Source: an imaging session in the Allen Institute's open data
# Two cells steer one spout: upper motor cortex in a task that needed no learning

A mouse was meant to earn water with one neuron in its motor cortex. In this session the patch of image wired to the water spout picked up two. Their centres were 7 µm apart, yet they had little in common. One burst when a trial began and eased off while the mouse drank. The other ignored the start of the trial and was active during drinking, along with nearly half of the other active cells.

The mouse succeeded on 56 of 61 trials, but neither cell measurably learned anything. Their ordinary resting activity, helped by imaging noise, was enough to bring the water. The session therefore shows the raw material that learning would have to work on: scattered groups of cells with different jobs, mixed down to the scale of immediate neighbours, in a tissue where stimulating one spot dims its surroundings.

## The circuit and the experiment

Layer 2/3 of motor cortex combines sensory, thalamic and cortical input and passes it to the deeper neurons that project to the brainstem and spinal cord. A brain–computer interface lets an experimenter decide which of its cells matters. In published work with this task, mice raised the activity of one chosen neuron about 2.2-fold within 40 trials, while most other cells changed little (Daie and colleagues, 2026, a bioRxiv preprint).

Here a nine-month-old, water-restricted male was imaged 30 times a second in primary motor cortex, 120 µm deep, near the top of layer 2/3. The field was about 830 µm wide. It held well over a thousand visible cell bodies, and 349 cells were active enough to give usable signals. The mouse's transgene supplies both a calcium indicator, XCaMP-G, and a light-gated channel, ChRmine, so cells could be watched and also stimulated. The records do not say which cell types were labelled or how much training the mouse had had. Activity is given below as percentage change from baseline fluorescence.

Each trial began with the spout withdrawing, followed by a tone. Brightness in the chosen patch then stepped the spout back toward the mouth. If it arrived within ten seconds, the next lick released water. A new trial followed three to five seconds later, once the patch had dimmed. The task lasted ten minutes and followed seven minutes of rest. Before the rest and after the task, a laser stimulated 90 sites one at a time, about 20 times each, with a flash every 0.6 s. All measurements below come from this one mouse on one day.

## Two touching cells keep different company

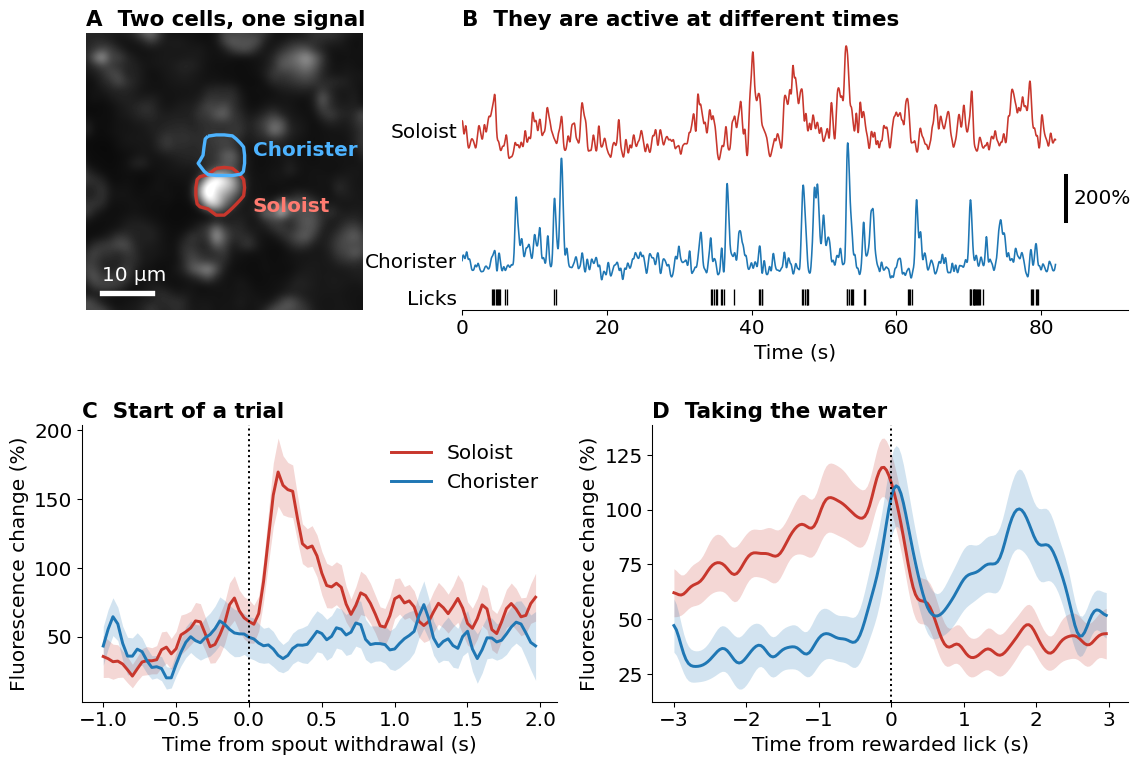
The two cells together explained 80% of the variation in the signal that drove the spout, taken over half-second intervals. The brighter cell contributed more, correlating with that signal at 0.80 against 0.53 for the dimmer one. With each other they correlated at only 0.15 during the task and −0.01 at rest. Two halves of one cell body would have risen and fallen together. The dimmer one is small in the image, however, and could be the edge of a cell body or another neuron's thick dendrite.

The brighter cell was a soloist, weakly tied to the average activity of the field (correlation 0.11). The dimmer was a chorister, in the top tenth of cells for following the crowd (0.54). Three cells correlated with the soloist above 0.3, whereas 36 did so with the chorister.

When the spout withdrew, the soloist's signal jumped by 78% of baseline, and the chorister did not respond (panel C). Both were active as the tongue reached the spout, and then they parted (panel D). Around one to two seconds later the soloist had dropped to 38% above baseline, from a session average of 56% that includes its bursts during trials. The chorister stood at 78%, against its average of 44%. The soloist's slow climb before the reward is no evidence of planning, because its own activity was what brought the spout.

Across the field, too, nearness said little about shared activity. Cells 30–50 µm apart had a mean correlation of 0.05, even lower than this pair's in the task, and so did cells 250–400 µm apart. The likely reason is that a neuron's activity depends on which axons contact its dendrites, and the position of its cell body says little about that.

## A small, scattered group marks the start of a trial

Only about 20 cells, 6% of the active ones, were excited at the start of a trial. They began to rise about 0.1 s after the spout started to withdraw. That is probably ahead of the tone at 0.18 s, although the timing is uncertain by about a tenth of a second. Their response did not fade over the session, and the brain barely moved at that moment. The trigger may have been the sound of the motor or the feel of the apparatus on the whiskers, or a quick movement made in reply.

The soloist was the third most reliable of these cells, rising on 50 of 60 starts. That is unusual for this task, in which experimenters aim to choose a cell with a weak start response so that there is something to learn. One detail set it apart. After the five missed trials, when the spout had less far to retreat, the group still responded but the soloist hardly did. Five trials make this only a hint.

The soloist's six closest partners in activity lay 150–560 µm away. Each was either excited at trial start or suppressed during drinking, as the soloist was. They were already its partners at rest, with correlations of 0.18–0.32 then and 0.24–0.32 in the task. Other cells in the field predicted 30% of its fluctuations in held-out data. The task thus tapped into a dispersed group that existed beforehand, plausibly held together by shared input.

## The controlling cells succeeded without measurably changing

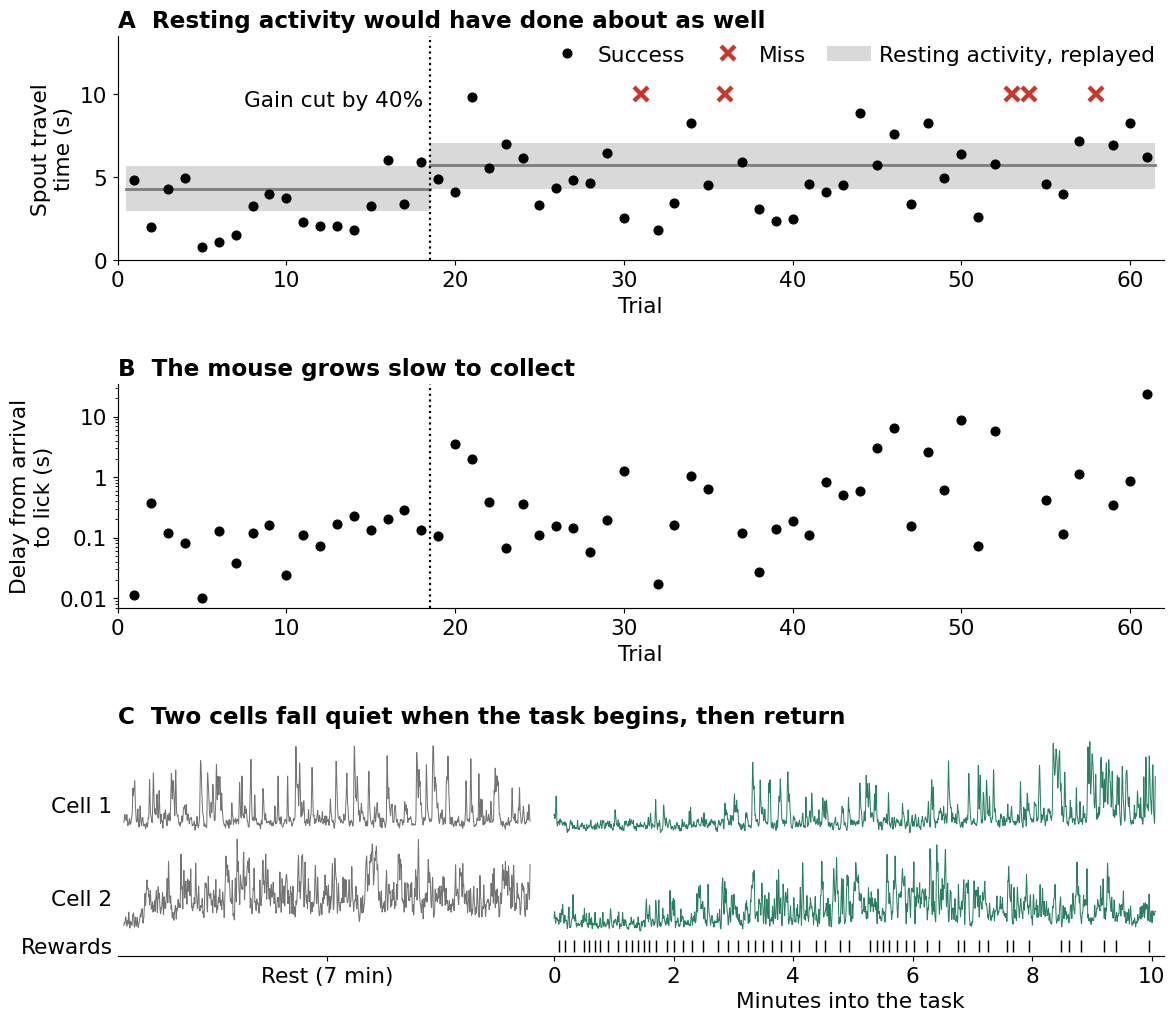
The spout took a median of 3.3 s to arrive in the first 18 trials. The gain of the interface was then cut by 40%. Counting misses as ten seconds, travel time rose to 4.8 s in trials 19–40 and to 6.2 s in the last 21 trials.

A simple rule linking brightness to spout steps, fitted to these trials, reproduced the real travel times closely (correlation 0.95). It could therefore show what the cells' resting activity would have earned, with no task and no reward. Resting activity would have succeeded on 100% of trials at the first gain and 98% at the second, taking 4.3 and 5.8 s. The grey bands in panel A show the middle half of those replayed times.

The instrument helped. About half of the signal's variance was frame-to-frame noise, and a single bright frame could step the spout. With the fastest fluctuations smoothed away, resting activity succeeded on only 18% of trials at the lower gain.

The cells did not visibly answer the cut in gain. Their activity from the first 18 trials, replayed at the lower gain, predicted 4.8 s, which is what trials 19–40 delivered. The soloist's raw fluorescence fell over the session. Once its slowly sinking baseline is allowed for, its activity during trials was flat, with a trend in the very middle of the population.

Modest learning could still have been missed. The comparison across the cut is uncertain by more than a second, and learning in the published work shortened trials by only 0.9 s. Real trials up to the fortieth were about a second faster than replayed rest, a margin at the edge of chance. The control signal's baseline also dimmed by 17%, twice as much as the field, which could hide a small compensation and probably explains much of the late slowing.

A reasonable guess is that the circuit had little to learn from. Reinforcement needs rewards that depend on what a cell does. Here water came almost regardless, on a signal that mixed two cells with noise.

## Two other cells return as the mouse loses its urgency

What did change was the mouse. In the first 18 trials it licked a median of 0.12 s after the spout arrived, and on 12 of them it was already licking beforehand. In trials 19–40 it was still prompt, at 0.16 s, but licked early on only 5 of 20 successes. In the last 21 trials the delay was 0.71 s, and early licking preceded only 2 of 18 successes. The final reward waited 24 s (panel B above).

Two cells, 240 µm apart and picked out after the fact, followed this arc in reverse (panel C). Both were busy at rest, went nearly silent when the task began, and came back after two to three minutes. The clearer one was strongly active for 45% of the rest period, 6% of the first 18 trials and 54% of the last 21. Licking alone does not explain this, since in stretches with no licking the early and late values were 8% and 57%. Nor does general fading, because these cells brightened while the field dimmed, though a drift in focus is not excluded. Only one other cell showed the pattern, and weakly.

They may be cells that an alert, eager state holds down, through neuromodulators or sustained inhibition. That is a guess. Arousal was not measured, and their return also coincided with the cut in gain, minutes before long delays became common. Neither cell predicted the delay on individual trials once the slow trend was removed.

## Drinking recruits nearly half of the active cells

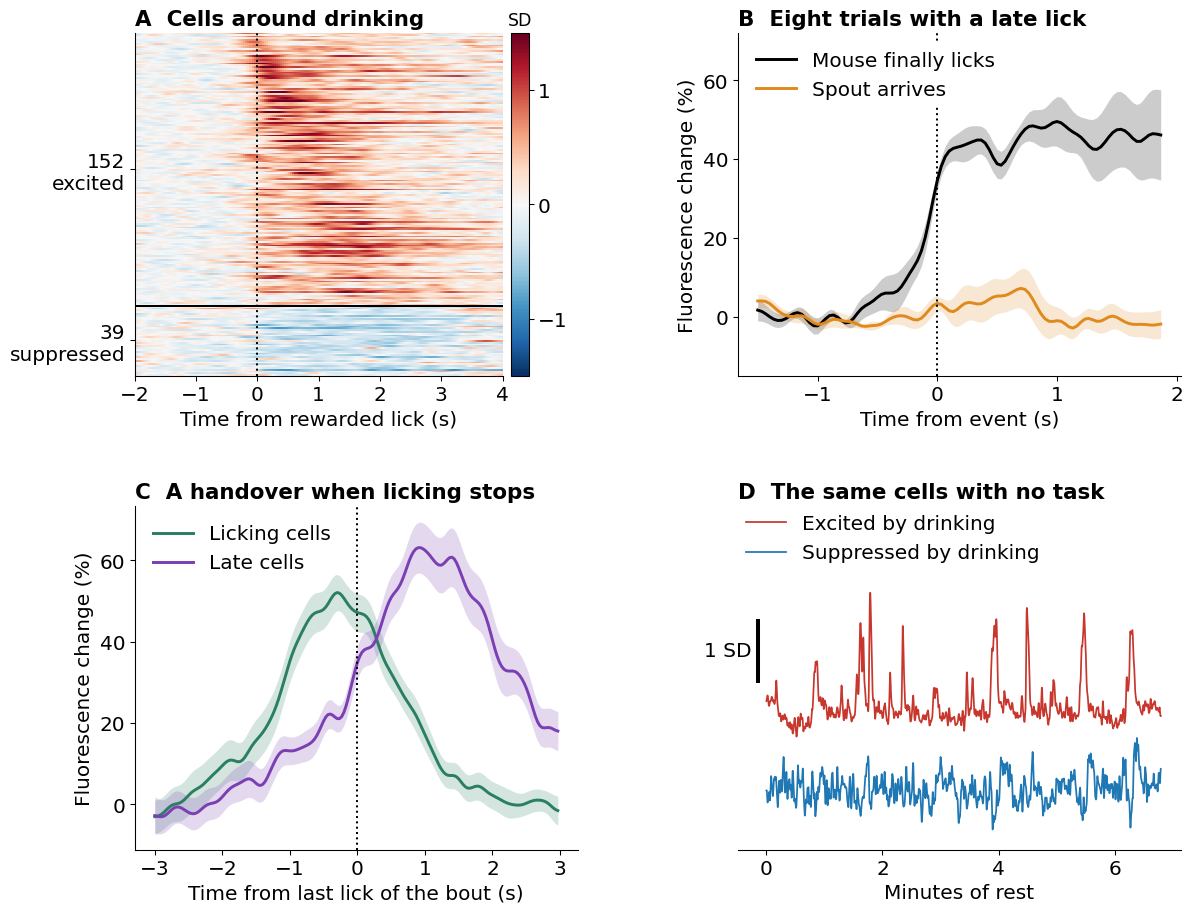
In the 2.5 s after the rewarded lick, 152 of the 349 active cells (44%) were excited and 39 (11%) were suppressed. The share in the tissue as a whole is lower: among some 700 visible cell bodies that could be measured, including quiet ones, about a fifth were excited. In the active cells the median changes were +29% and −14%. The excited cells began to rise about a quarter of a second before the tongue touched the spout, and their peaks spread across the next two seconds. Panel A orders them on half of the trials and shows the other half.

The mouse's growing slowness provided a natural experiment. On eight trials the spout arrived and then sat untouched for 2 to 24 s. Its arrival, which had no cue of its own and may have gone unnoticed, moved the excited cells by just 3%. When the mouse finally licked, they rose by 44%, and they rose on all eight trials (panel B). This population follows the act of collecting water rather than its availability. The lick and the water came together, so these trials cannot separate the two.

Glow from surrounding tissue did not produce the response: between 138 and 171 cells were excited, however lightly or heavily that glow was subtracted. The brain shifted about 2 µm as licking began, and allowing for this left 146 excited cells. The same allowance removed half or more of those responding right at tongue contact. Because the shift began at about the same moment as the cells' rise, the early onset could reflect a motor command, sensation from the moving body or, in part, the shift itself.

A few cells were enough to tell licking from not licking in held-out half-second intervals. On a scale where 0.5 is chance and 1 is perfect, the best single cell scored 0.72, the best ten 0.85 and all 349 about 0.90. Randomly chosen cells needed 50 to 100 to match the best ten. Brain motion alone scored 0.80, so the readout may reflect the whole bodily act as much as the tongue.

## Late cells peak after licking, and also burst at rest

A bout of licking lasted a median of 0.85 s, but the cortex stayed busy for longer. Among the excited cells, about 25 were reliably more active during the bout, and roughly 10 to 18, depending on the criterion, were more active after it. Averaged over held-out trials, the licking cells peaked 0.3 s before the last lick and the late cells 0.9 s after it (panel C above). The late peak came 3.1 s after the reward in the longest third of bouts, against about 1.9 s in shorter ones, but that difference vanished if half-second pauses counted as ending a bout. Trial by trial, the link to bout length was weak (correlation 0.18, not significant). The handover is loose, and these cells are not a precise stop signal.

They might look like cells that evaluate the reward, but they did not need a reward to become active. With no task running, the field produced eight bursts lasting 2–6 s each (panel D). These recruited 68% of the drinking-excited cells, compared with about 30% of the cells that drinking left unmoved. Of the 39 drinking-suppressed cells, 18 were suppressed again and only four were excited. About nine in ten of the late cells took part, rising by a median of 84%, about twice as much as the licking cells.

A similar burst occurred during the task. About seven minutes in, the brain jolted with no lick recorded and no water given. The drinking-excited cells rose by about 65%, more than for a typical reward.

Much of the apparent reward response is therefore a pattern that the circuit also produces unrewarded. Uninstructed movements are known to shape activity across the mouse brain, especially in motor regions (Wang and colleagues, 2025, Nature Neuroscience). The late cells may accompany something the mouse does both after drinking and when idle, such as moving its jaw or resettling its paws. No video was available to check, and licks were not logged at rest.

## Stimulating one spot dims the cells around it

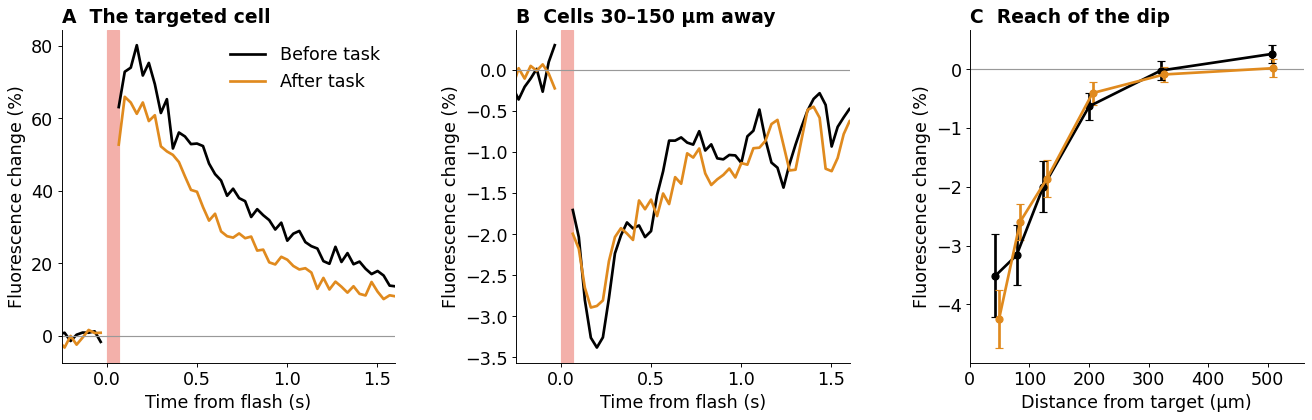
A brief laser flash reliably drove its target. Before the task, 86 of the 90 targets responded, with a median rise of 69%. Strong excitation hardly spread. Responses that repeated before and after the task occurred in roughly one in five pairs within about 30 µm, close enough for stray light to explain them. They occurred in none of the roughly 6,000 pairs that lay clearly farther apart, although 20 flashes per site are too few to reveal weak connections.

The main effect on other cells was a dip. Cells 30–150 µm from the target dimmed by an average of 2.5%, far more than with shuffled target positions. The dip was 3–4% at 30–60 µm, 2% at 100–150 µm, and absent beyond 250 µm. It surrounded 71 of the 77 targets that could be mapped. After the task it was again 2.5%, around 67 of the 77, with no detectable change in strength. The patch that drove the spout, monitored only in this second round, dimmed by 8% when sites near it were stimulated.

The dip went on deepening after the light was off, reached its lowest point at about 0.2 s, and then mostly recovered within a second. That timing fits a pause in firing better than an optical artefact. The probable mechanism is that activated cells recruit local inhibitory interneurons, which contact many neighbours. Single-cell stimulation produces suppressive surrounds in auditory and parietal cortex, outside a central zone of excitation (Khoury, Ferrone and Runyan, 2025, Journal of Neuroscience). In motor cortex, Daie and colleagues stimulated groups of cells and found net excitation out to about 60 µm. Here suppression already dominated at 30–60 µm.

Some results fit the simple account less well. The dip depended only weakly on how strongly the target responded (correlations of −0.27 and −0.19 in the two rounds), and it appeared around some targets that barely responded. It was not reliably deeper in more active neighbours, and in these rounds each cell's signal included the glow of the tissue around it. The light may also have driven unseen dendrites or interneurons, and a local effect of the light itself is not excluded. The surround is clear for a stimulated spot, and less so for a single neuron.

## What this suggests about the circuit

In this field, distance predicted how cells responded to a local flash but hardly predicted which cells were active together. One reading is that input from elsewhere selects scattered groups, for the start of a trial, for licking and for what follows, while local inhibition acts broadly on whatever lies nearby. If so, two touching cells can sit under the same inhibition and still serve different groups, as the soloist and chorister seemed to. Whether a stricter task would have strengthened one of them, or drawn the two together, is a question this easy session never put to the circuit.

